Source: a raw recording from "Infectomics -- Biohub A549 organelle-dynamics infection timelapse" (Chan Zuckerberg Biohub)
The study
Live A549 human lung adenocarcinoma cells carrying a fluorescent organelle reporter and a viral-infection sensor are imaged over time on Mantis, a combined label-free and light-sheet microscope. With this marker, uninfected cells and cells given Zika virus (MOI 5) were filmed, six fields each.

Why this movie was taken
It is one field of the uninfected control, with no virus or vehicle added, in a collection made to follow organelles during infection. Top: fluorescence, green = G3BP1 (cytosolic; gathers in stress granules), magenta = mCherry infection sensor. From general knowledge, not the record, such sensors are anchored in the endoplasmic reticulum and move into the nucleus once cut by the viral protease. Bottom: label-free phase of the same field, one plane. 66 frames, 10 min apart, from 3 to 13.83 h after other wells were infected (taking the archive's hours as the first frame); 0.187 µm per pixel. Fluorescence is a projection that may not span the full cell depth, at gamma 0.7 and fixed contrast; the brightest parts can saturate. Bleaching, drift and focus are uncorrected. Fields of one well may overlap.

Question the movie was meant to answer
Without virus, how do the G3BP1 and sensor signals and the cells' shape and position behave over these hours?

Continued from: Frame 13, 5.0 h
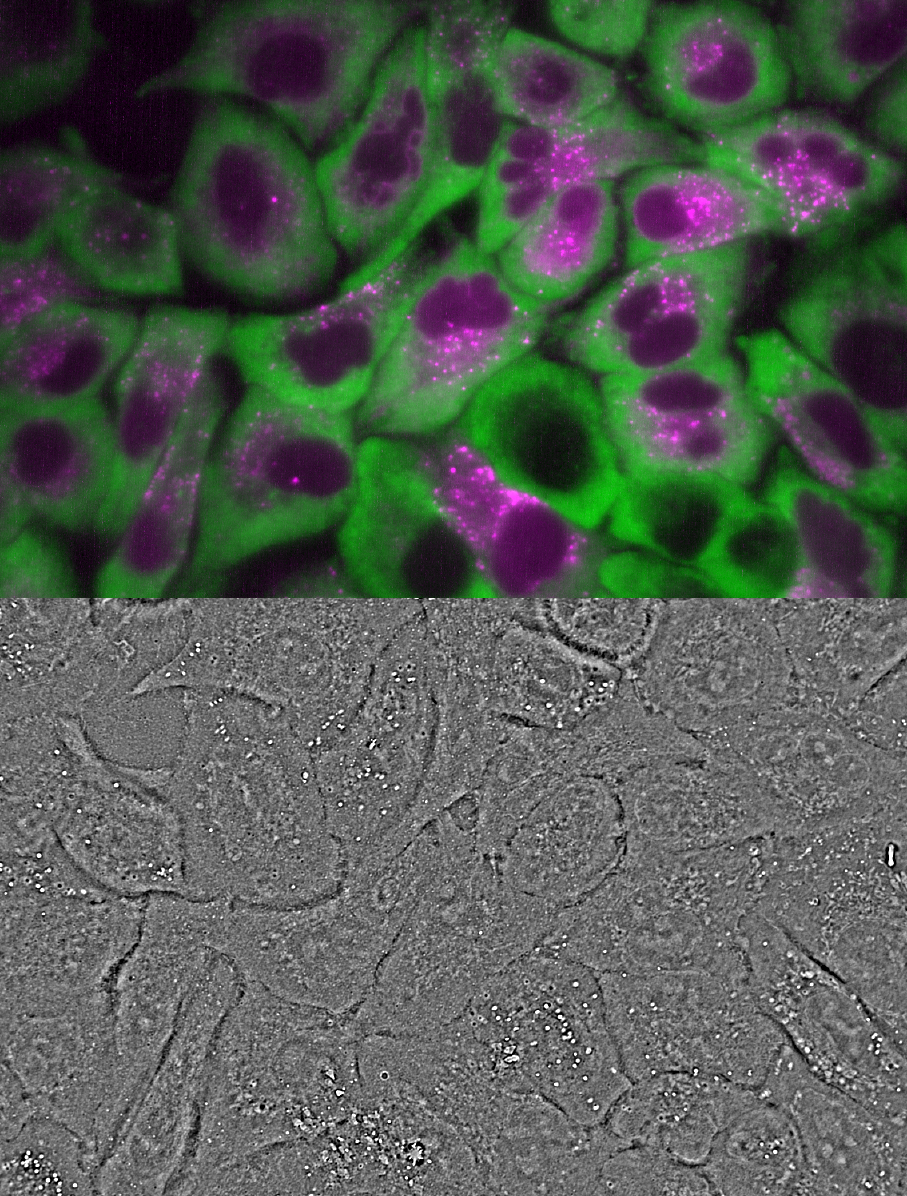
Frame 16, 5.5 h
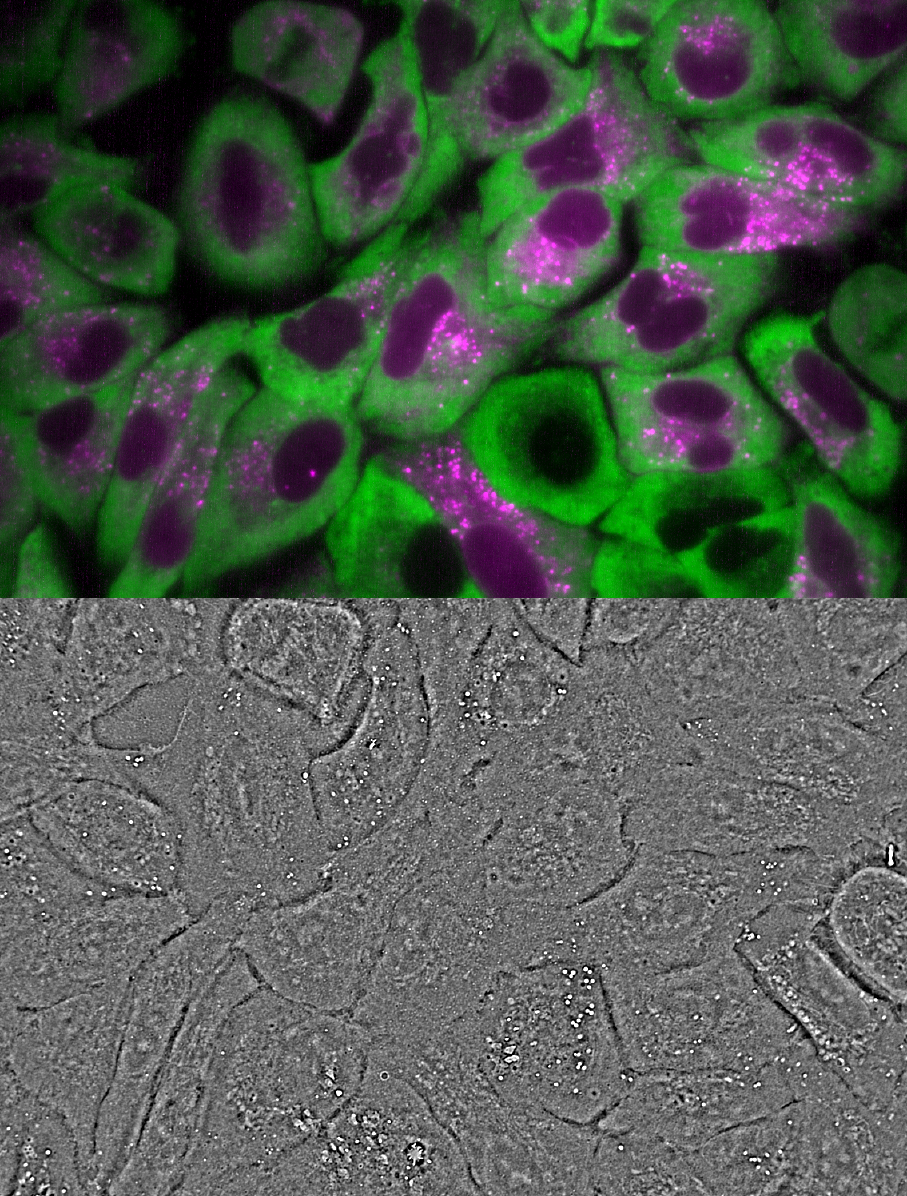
Two more cells enter mitosis. The broad cell near the top left and the large right-edge cell still have intact, G3BP1-excluding nuclei at 5.3 h. By 5.5 h both have rounded, become refractile and let G3BP1 into the former nuclear space, consistent with envelope breakdown. The top cell contains a G3BP1-poor band, probably its metaphase plate, with sensor haze kept toward the periphery, as expected if spindle and chromosomes exclude ER. G3BP1 looks dimmer in both, perhaps because rounded cells extend beyond the projected depth.

The bright top-edge cell was dividing rather than detaching: two separate bright bodies now occupy its place, and darker nuclear areas are returning.

The many-lobed nucleus above the recent upper daughters consolidates into a broader, less divided shape, so its lobing is at least partly reversible, perhaps as import expands the envelope. Those daughters' nuclei also enlarge, while the cell with one large and one small nucleus barely changes. G3BP1 forms no obvious stress granules, and interphase nuclear sensor signal shows no clear rise.

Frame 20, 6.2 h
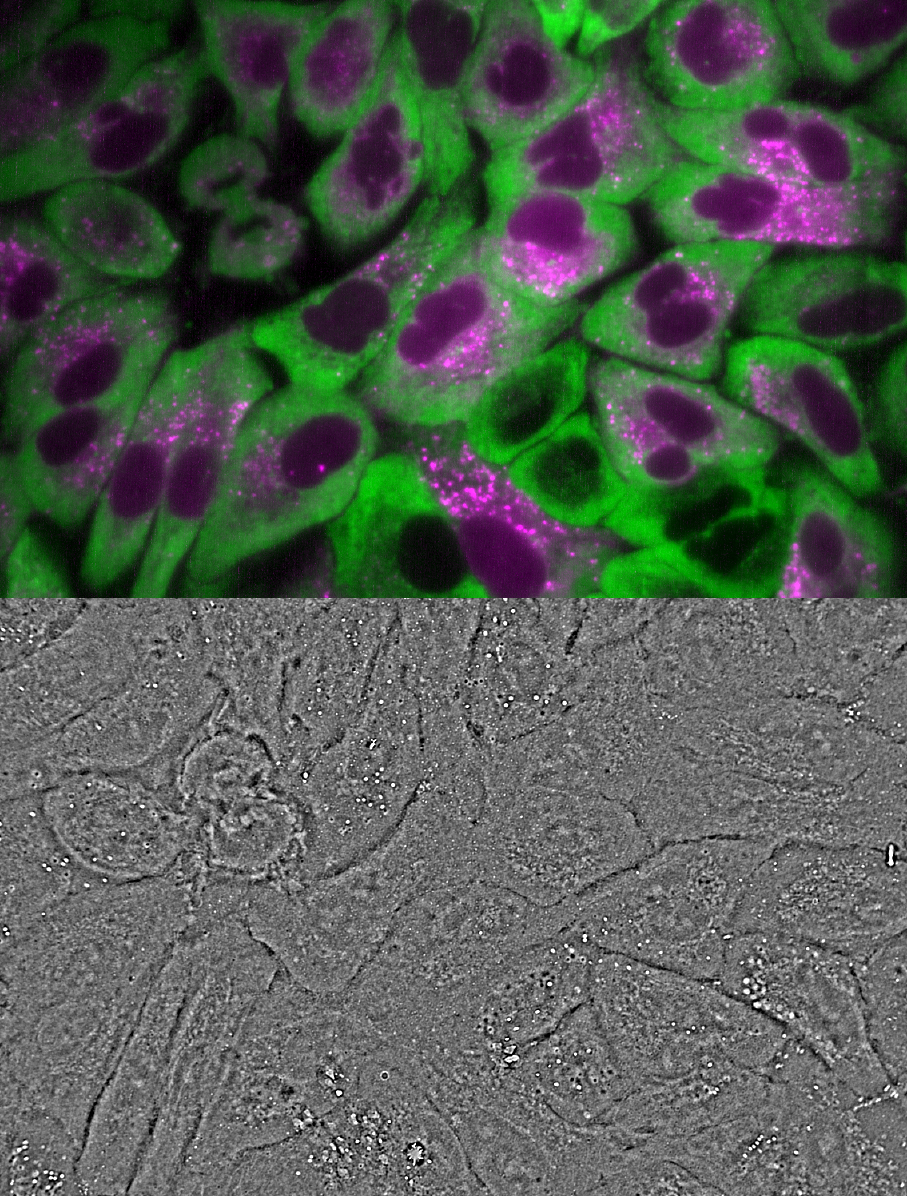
Four cells are at different stages of division, and those that have exited mitosis rebuild the interphase state. The bright G3BP1 cell below centre, still nucleated at 5.5 h, is a small sphere with a G3BP1-poor bar, probably its metaphase plate, at 5.7 h. By 5.8 h it is two daughters, which enlarge and regain clear G3BP1-excluding nuclei by 6.2 h. The top-left metaphase cell also yields two daughters, each now with sensor signal. The right-edge cell flattens and regains its nucleus by 5.8 h, consistent with mitotic exit, though its sister probably lies outside the field.

The large upper-left cell keeps its nucleus until 5.8 h, becomes refractile as G3BP1 enters the nuclear space at 6.0 h, and is cleaving at 6.2 h. Its constricted neck implies actomyosin contraction, and its uneven margins suggest polar blebbing. A neighbour spreads into space nearby.

G3BP1 forms no obvious granules, and the low-sensor daughters' nuclei stay dark, so the nuclear baseline probably depends on sensor expression.

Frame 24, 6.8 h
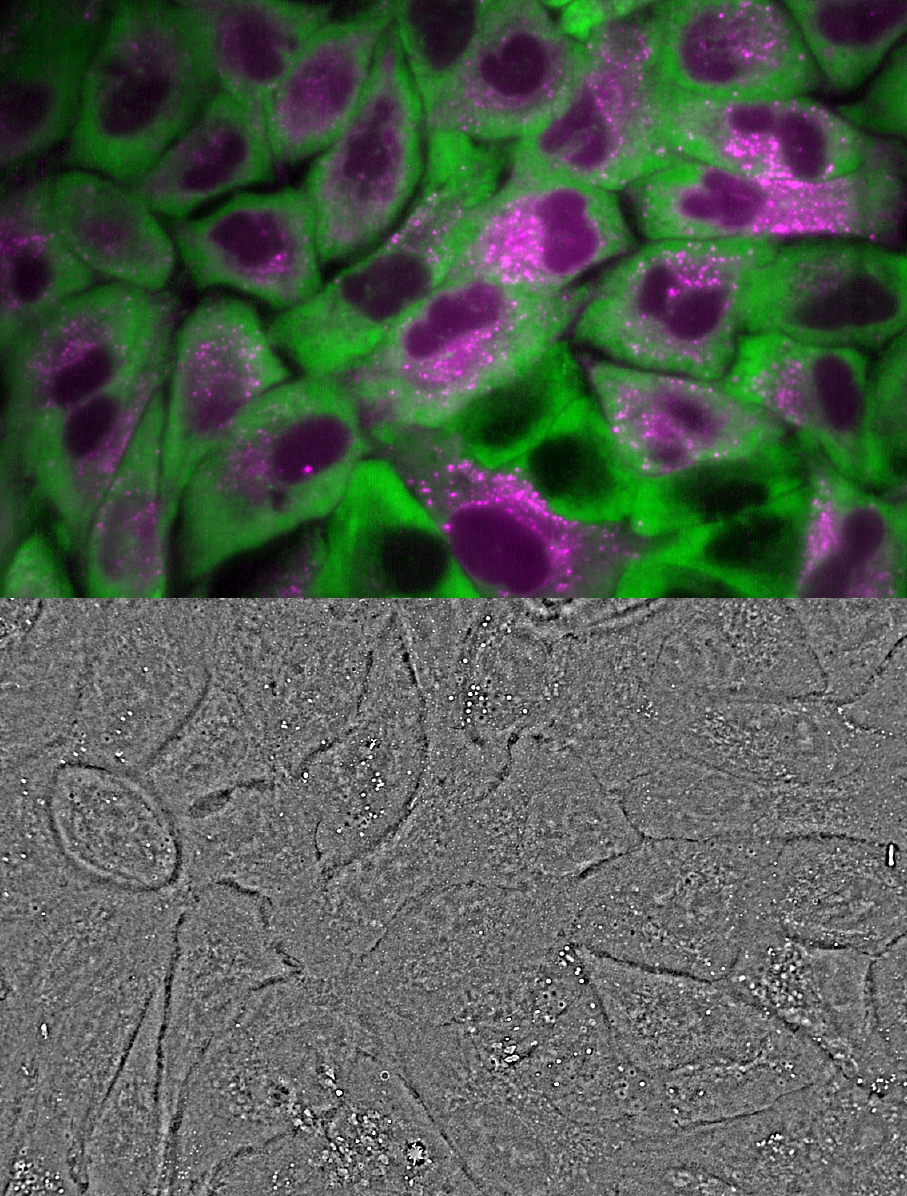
The upper-left cleaving cell completes cytokinesis and its daughters rejoin the sheet. By 6.3 h the uneven, pinched form is gone: the lower daughter is compact, with a G3BP1-excluding nucleus and sensor puncta beside it, and its probable sister is elongated above. Both then broaden into polygons more slowly, closing most of the mitotic gap but leaving a cleft between them. Relaxing cortex and new adhesions probably drive this.

The paired cells below slide apart, one advancing into the vacated space and the other moving away, showing that contacts here are loose enough for neighbours to migrate past each other.

In the high-sensor cell above the centre, puncta shift from beneath the nucleus to its side, probably as nucleus and centrosome reposition.

A central cell briefly shows small G3BP1-excluding holes at 6.3 h, perhaps macropinosomes. Several nuclei look less distinct by 6.8 h, but similar blurring in separate cells suggests focus change rather than sensor relocation or envelope breakdown. G3BP1 forms no obvious stress granules.

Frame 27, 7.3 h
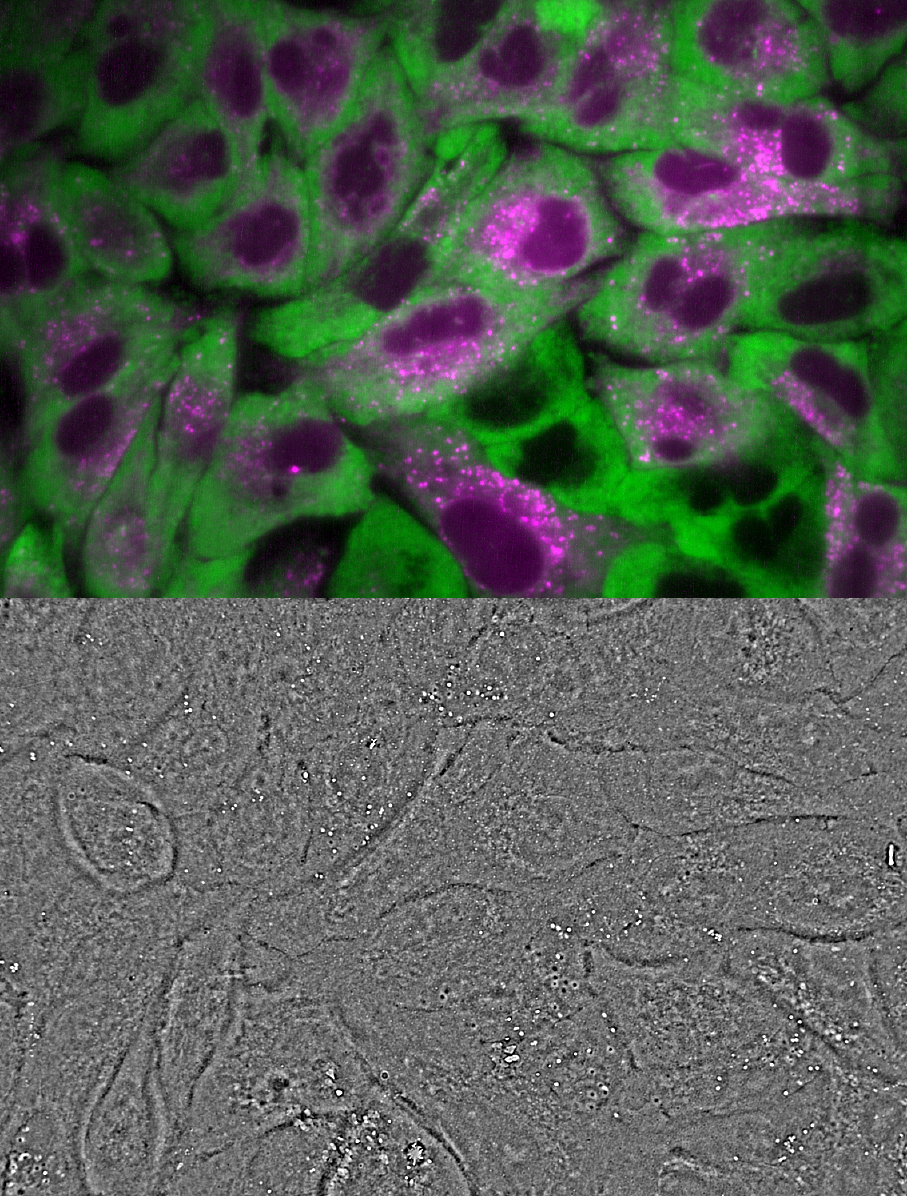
A bright G3BP1 cell at the lower edge, beside the cell with the large sensor-positive nucleus, enters mitosis. Its dark nucleus persists through 7.2 h. By 7.3 h its pointed extension has retracted into a rounded outline, phase shows a strong curved margin, and G3BP1 fills most of the former nuclear space. A mottled G3BP1-poor patch remains, probably condensed chromosomes in prometaphase. Envelope breakdown would admit cytosolic G3BP1, while cortical tension and adhesion loss open the gap to its neighbours.

On the left, a broad cell progressively narrows and draws away from its neighbour, opening a gap by 7.2 h. Its nucleus remains, so this looks like migration or contraction rather than mitotic rounding.

The lower-right daughters' nuclei are conspicuously lobed again. They were lobed soon after division, at about 5.2 h, and smoother near 5.8 h, so their shape swings back and forth over hours, which favours cytoskeletal reshaping over folds left only by nuclear reassembly. Several other nuclei look sharper again, supporting a focus change at 6.8 h. Nuclear sensor signal shows no clear rise, and G3BP1 forms no obvious stress granules.

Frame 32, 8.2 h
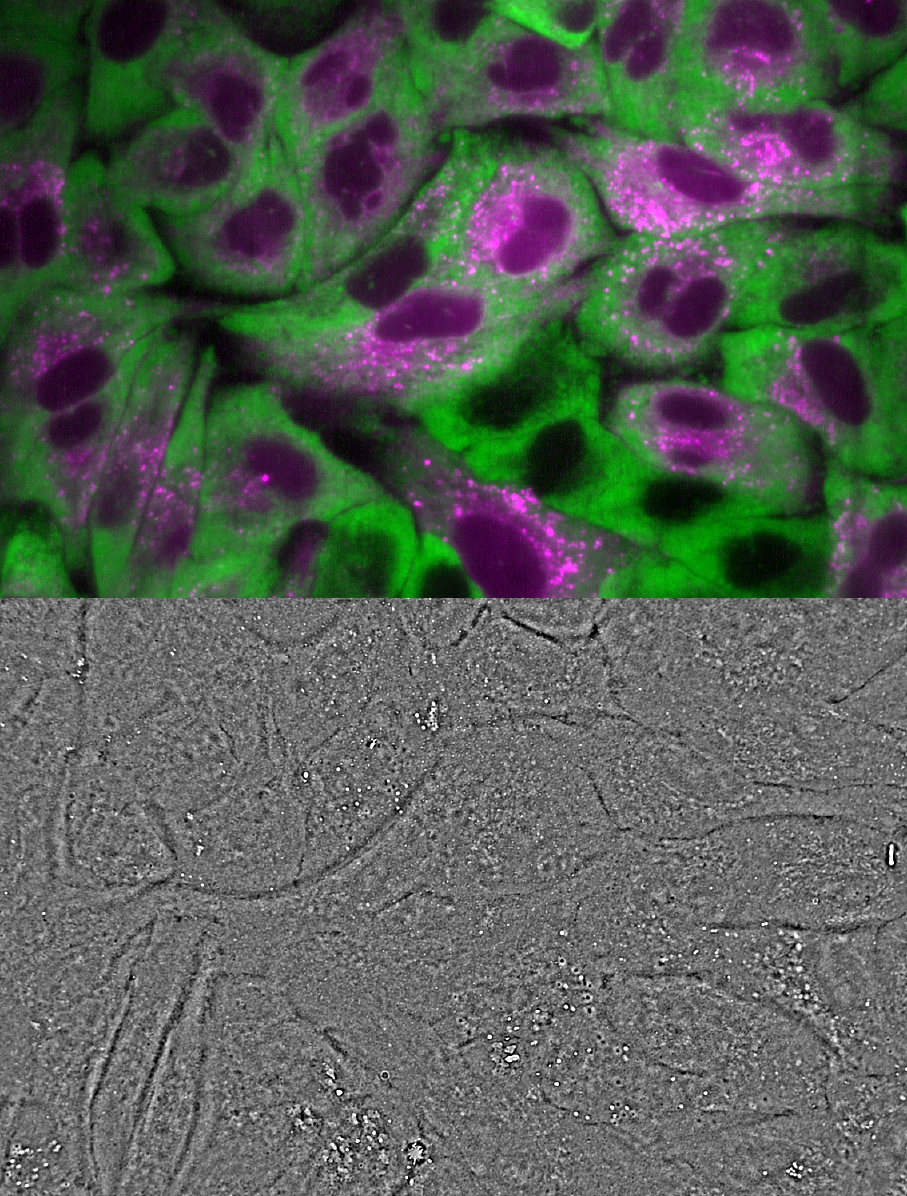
The bright G3BP1 cell at the lower edge completes division, confirming mitotic entry. At 7.5 h a G3BP1-poor ring surrounds a G3BP1-filled centre, perhaps chromosomes arranged around a spindle viewed end-on. By 7.7 h two daughters have G3BP1-excluding nuclei, and by 8.2 h these have become larger and clearer, as expected with resumed nuclear import.

The neighbouring low-sensor daughters lose most of their nuclear lobing between 7.3 and 8.0 h, one by about 7.8 h and the other, still notched then, by 8.0 h. This bout of lobing was therefore reversible like the earlier one, probably through changing cytoskeletal load, with envelope expansion perhaps helping.

In the cell with one large and one small nucleus, the large nucleus emerges from under the sensor puncta, which now lie between the two nuclei. Both nuclei persist throughout, so this is probably organelles and nuclei repositioning around a shared centrosomal region, not anaphase.

The compact left-hand cell flattens, losing its strong phase outline, while the slender cells below align side by side. G3BP1 forms no obvious stress granules, and nuclear sensor shows no clear rise.

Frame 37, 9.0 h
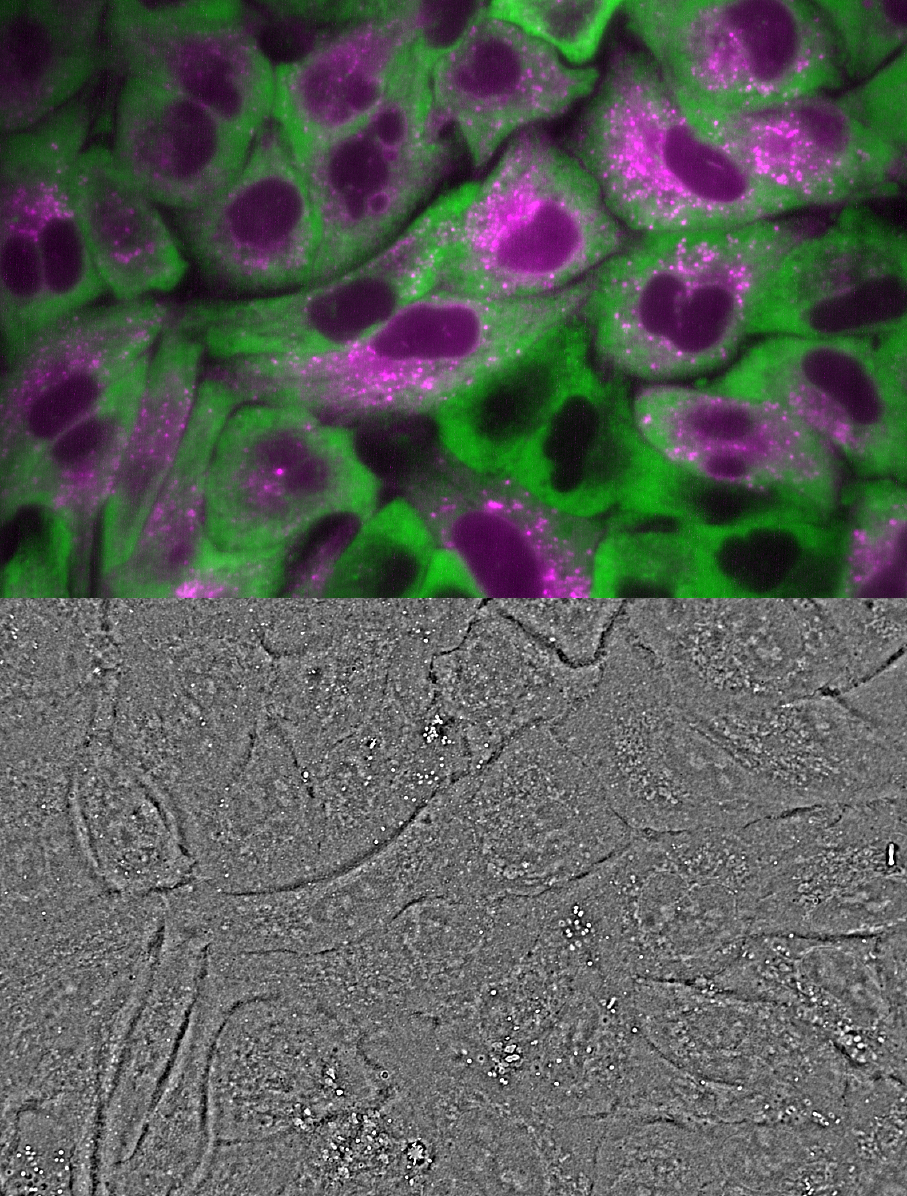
The sheet rearranges without any clear new mitosis in this stretch. The high-sensor cell above centre draws its tapering edge into a compact triangular apex, and a gap opens between it and the cells above, while its neighbour toward the upper right broadens. Its scattered sensor puncta pack into a denser cluster beside the nucleus, probably through dynein-driven transport toward the centrosome, although the change in cell shape could also crowd them. The nucleus there looks slightly brighter, but overlying puncta could account for that, and the sensor background steps up across the whole field at 8.3 h, in infected and control wells alike. No other nucleus clearly gains sensor.

The lower-right low-sensor nuclei that smoothed by 8.0 h stay mostly smooth. Instead, in the central low-sensor pair, born at about 5.8 h, one nucleus elongates and notches from about 8.7 h. Fresh notching some three hours after division favours changing mechanical load over incomplete reassembly. Above the long cleft, a nucleus keeps small G3BP1-excluding satellites, either lobes or micronuclei.

The compact left-hand cell regains a strong phase outline but keeps its nucleus, so its flattening was temporary. G3BP1 forms no obvious stress granules.

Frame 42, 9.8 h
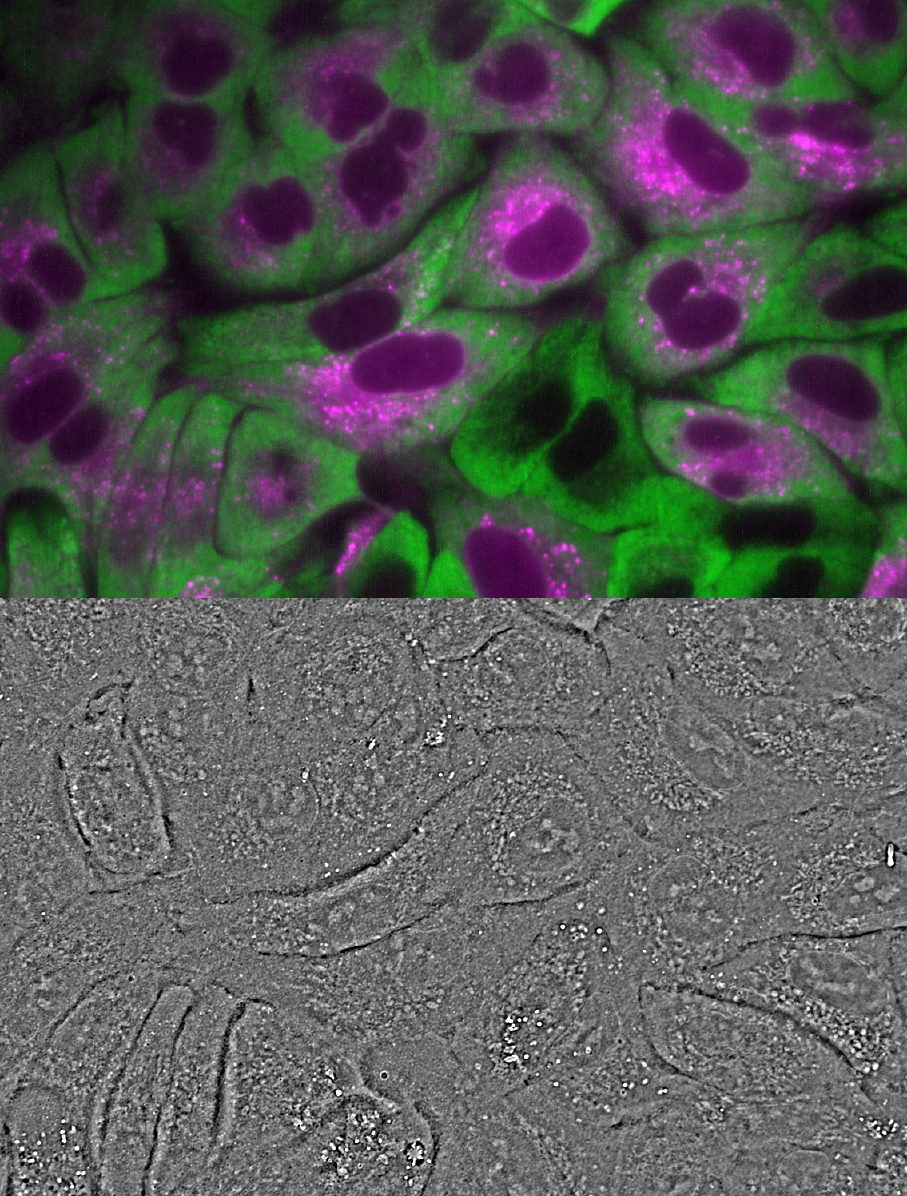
Most of the sheet stays in interphase and keeps remodelling, but one cell is starting mitosis: beside the slender cells, a nucleus that was whole at 9.7 h is now a shrunken, patchy G3BP1-poor area among sensor puncta, probably prometaphase after envelope breakdown. Elsewhere cells mainly change contacts and nuclear shape. The high-sensor cell above centre blunts its triangular apex and broadens, so that contraction was temporary. Its nucleus shows no sustained sensor gain, weakening the hint of brightening at 9.0 h.

In the central low-sensor pair, the notched nucleus becomes a smooth oval by about 9.5 h and ends up close to its sister across a now-clear cell boundary. Meanwhile, a rounded nucleus at the upper left acquires a notch. Opposite changes in the same period fit local mechanical load better than a sheet-wide cell-cycle programme.

Near the upper right, puncta move from beside a nucleus to a dense band beneath it as the nucleus becomes two-lobed, probably with centrosomal repositioning. The bilobed nucleus at right keeps puncta in its cleft, where a centrosome may sit. The slender cells at lower left remain aligned in parallel. G3BP1 forms no obvious stress granules.

